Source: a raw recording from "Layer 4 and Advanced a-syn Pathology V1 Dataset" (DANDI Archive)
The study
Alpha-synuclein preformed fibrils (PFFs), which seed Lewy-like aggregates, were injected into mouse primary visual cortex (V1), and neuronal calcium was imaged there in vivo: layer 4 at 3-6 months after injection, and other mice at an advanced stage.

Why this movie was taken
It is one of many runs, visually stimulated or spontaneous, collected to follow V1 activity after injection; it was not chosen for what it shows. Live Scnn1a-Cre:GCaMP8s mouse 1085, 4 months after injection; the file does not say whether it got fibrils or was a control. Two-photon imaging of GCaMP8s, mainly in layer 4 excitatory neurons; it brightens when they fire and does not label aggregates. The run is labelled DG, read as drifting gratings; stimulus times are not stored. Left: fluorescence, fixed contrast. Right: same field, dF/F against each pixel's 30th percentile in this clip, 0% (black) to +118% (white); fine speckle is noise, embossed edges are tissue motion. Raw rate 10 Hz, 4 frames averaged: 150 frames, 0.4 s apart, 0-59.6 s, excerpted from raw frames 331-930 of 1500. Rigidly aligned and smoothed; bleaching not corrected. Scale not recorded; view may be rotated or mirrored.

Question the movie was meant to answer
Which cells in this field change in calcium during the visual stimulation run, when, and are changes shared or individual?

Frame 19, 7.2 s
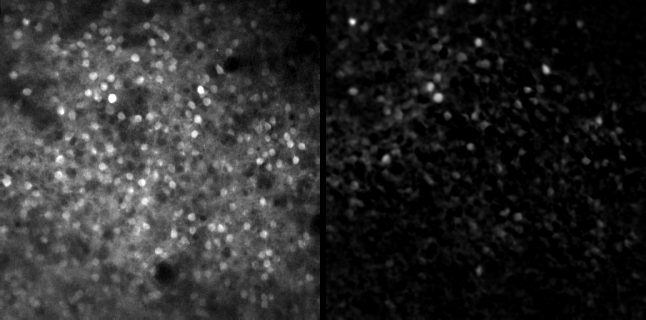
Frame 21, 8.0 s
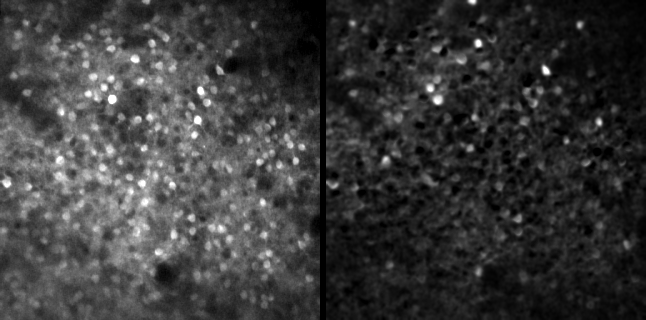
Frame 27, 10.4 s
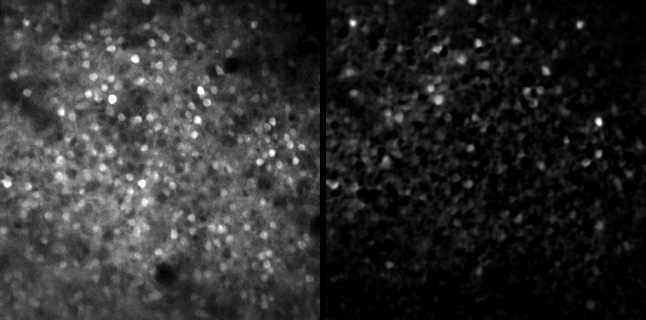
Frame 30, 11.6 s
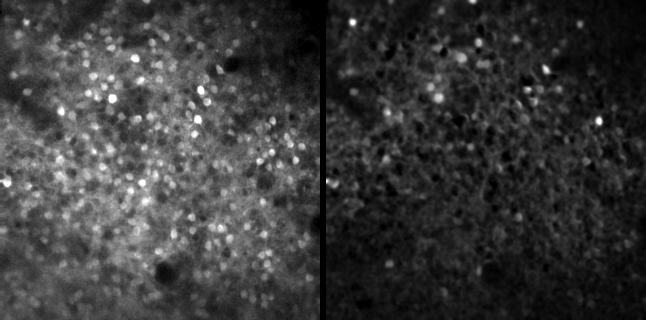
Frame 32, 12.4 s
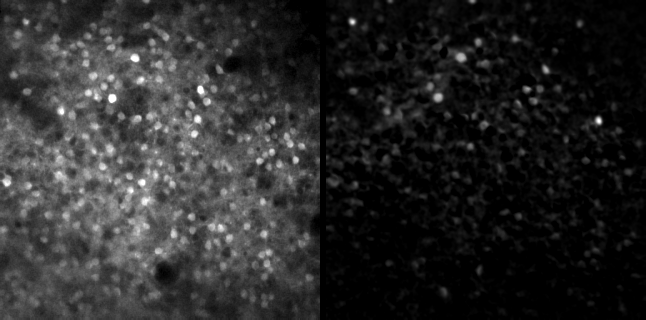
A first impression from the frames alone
Shared bouts fall into two groups about half a 4 s cycle apart, and some cells join only one group. The bout times in my notes sort by phase. Those near 8.0, 11.6, 16.0, 19.2, 23.6, 39.6, 43.6, 47.6 and 52.0 s fall close to a cycle boundary. Those near 5.6, 9.6, 33.6, 37.6, 41.6, 45.2 and 53.6 s fall about 1.6 s into the cycle. The left-central neuron fires at the second phase and is not bright at the 39.6 or 47.6 s bouts. A simple reading is that common input arrives at both grating onset and offset (or blank onset), and that single layer 4 cells inherit one of the two transients. The notes report a 4 s rhythm with different phases but do not separate the neuropil bouts into two classes with different member cells. If it holds, ON-like and OFF-like trial responses may be separable without stimulus times. It may be a sorting effect, because there are few bouts and no stimulus log.

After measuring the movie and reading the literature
Two preferred firing moments per 4-second grating cycle
In one mouse's visual cortex, activity repeats every 4 seconds during grating runs, and about 80 of 260 measured neurons in this movie keep to that beat, mostly preferring one of two moments about 1.6 seconds apart, perhaps the start and the end of each stimulus.

What could not be tested comes first: stimulus times are not stored and only 15 cycles per movie are available, so whether the two moments are stimulus onset and offset is inferred.

What is seen is firm. In this layer 4 field the shared signal folds best at 4.00 s, with peaks at 0 and 1.6 s. Bout times fit two groups per cycle and not one, although the single spectral lines are only marginal once corrected. The cells are clearer: about 80 of 260 lock to 4.0 s, against 0 to 3 at neighbouring periods. Their preferred phases are bimodal, at 0.01 and 1.59 s, far better described by two groups than one. Preference measured in some cycles predicts the others, 14 of 14 left-out cycles. The left-central neuron fired 11 of 11 transients at the second phase and was not bright at 39.6 or 47.6 s, as the reader said; the lower-central structure did so in 9 of 12.

Three measurements narrow the claim. Cells responding at both phases are as common as chance predicts (27 against 19.4), so these are preferences and not exclusive classes. Agreement between halves is moderate (about 0.5), and in the second 1085 run odd/even agreement is only 0.30. And the two-phase pattern is found in both grating runs of mouse 1085 but in neither of two other mice: 1807 has one peak and 1780 too few locked cells.

The rhythm itself belongs to the grating runs. One field of mouse 1085 had 53 of 208 cells locked in the grating run and 1 of 237 in the spontaneous run; a second mouse's spontaneous run had 1 of 247. Four-frame averaging does not create the second peak from responses at 1.5-4 Hz; a 1 Hz modulation would, but at the wrong spacing. The excerpting fixes the phase origin arbitrarily but cannot create locking. Lateral motion and light leak do not follow the cycle.

The best reading is a trial of perhaps 2 s grating and 2 s blank, with some cells driven by the grating and others by its removal (0.65). Two stimuli per trial, or a slow grating read by phase-selective cells, remain possible. ON cannot be told from OFF, and nothing can be said about fibrils.

Onset- and offset-preferring neurons in V1 are established knowledge; the nearest paper opened, PMC9072422, maps ON and OFF cells in mouse V1 including layer 4. What is left is modest: trial phase can be recovered in this mouse from recordings whose stimulus log is missing.

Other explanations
1. Two different stimuli or two parts of one stimulus per 4 s (two gratings without blank; static then moving): not excluded; 0.17.
2. Phase-selective cells following a slow grating (about 0.5-1 Hz) that restarts each trial. A simulated 1 Hz modulation does give two peaks in the fold, but 0.8 s apart and not 1.6 s; slower drift was not simulated. Near-uniform phase of the 2 s rhythm across the field argues against it; 0.09.
3. Late rebound after onset: PMC4537103 failed to see evident late LFP activity for flashes over 200 ms; 0.06.
4. Aliasing by 0.4 s averaging: simulated 1.5-4 Hz responses in a 2 s on/2 s off trial give one peak, not two; little remaining weight (0.02).
5. Sorting effect: rejected for cells by period specificity, one-peak null and left-out cycles; the reader's hand-sorted bouts alone would not have sufficed.
6. Lateral motion, light leak, neuropil contamination: not supported; axial motion only judged by image sharpness.
7. Spontaneous or state rhythm: not seen in 2 spontaneous movies.

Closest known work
Nearest: PMC9072422 (opened, passages), ON- and OFF-responding neurons in mouse V1, about 25% of data estimated as layer 4. Same: cells differ in preferring light onset or offset. Differs: luminance receptive-field kernels and surface clustering; here trial phase in grating runs, with no significant clustering (same-group nearest neighbour 0.63 against 0.51, p=0.086). Left as new: only that two trial phases can be recovered from Scnn1a GCaMP8s data without stimulus times, in one mouse.
PMC4537103 (opened, passages): early and late V1 responses to grating flashes, and mention of a well-known OFF response; differs in layer, method, and that the early-responding cells are preferentially reactivated late.
PMC5519560 (opened, passages): V1 neuropil responses to moving gratings in layer 2/3; passages read do not separate onset and offset.
PMC6971207 (opened, passages): Scnn1a layer 4 responses to phase-reversing gratings; different question.
PMC8643497 (opened, passages): fibril model, somatosensory layer 2/3, quiescence and whisking.
PMC11507930 (opened, one passage): synuclein inclusion imaging, no activity. PMC6098074 (opened, passages), PMC7092962 and PMC11039481 (opened, offset terms not matched).
Onset, offset and on-off cells in V1 are established knowledge.

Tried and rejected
Claim of two exclusive cell classes: withdrawn, since double responders are at chance level and amplitudes are continuous. Claim that the two groups generalise across mice: withdrawn, 0 of 2 other mice. Matching cells between the two 1085 grating runs: different fields (image match 0.08), not testable. Repeating orientation order: none convincing. Spatial clustering: p=0.086. Same-phase index in the spontaneous field-matched run: held-out r 0.10 and -0.07. In 1304 spontaneous, held-out fold agreement was negative (-0.144) and the index r was negative too, so the filter does not manufacture positive agreement there. One script failed on syntax. The 1500-frame test could not be done; each movie holds 600 raw frames, 15 cycles.

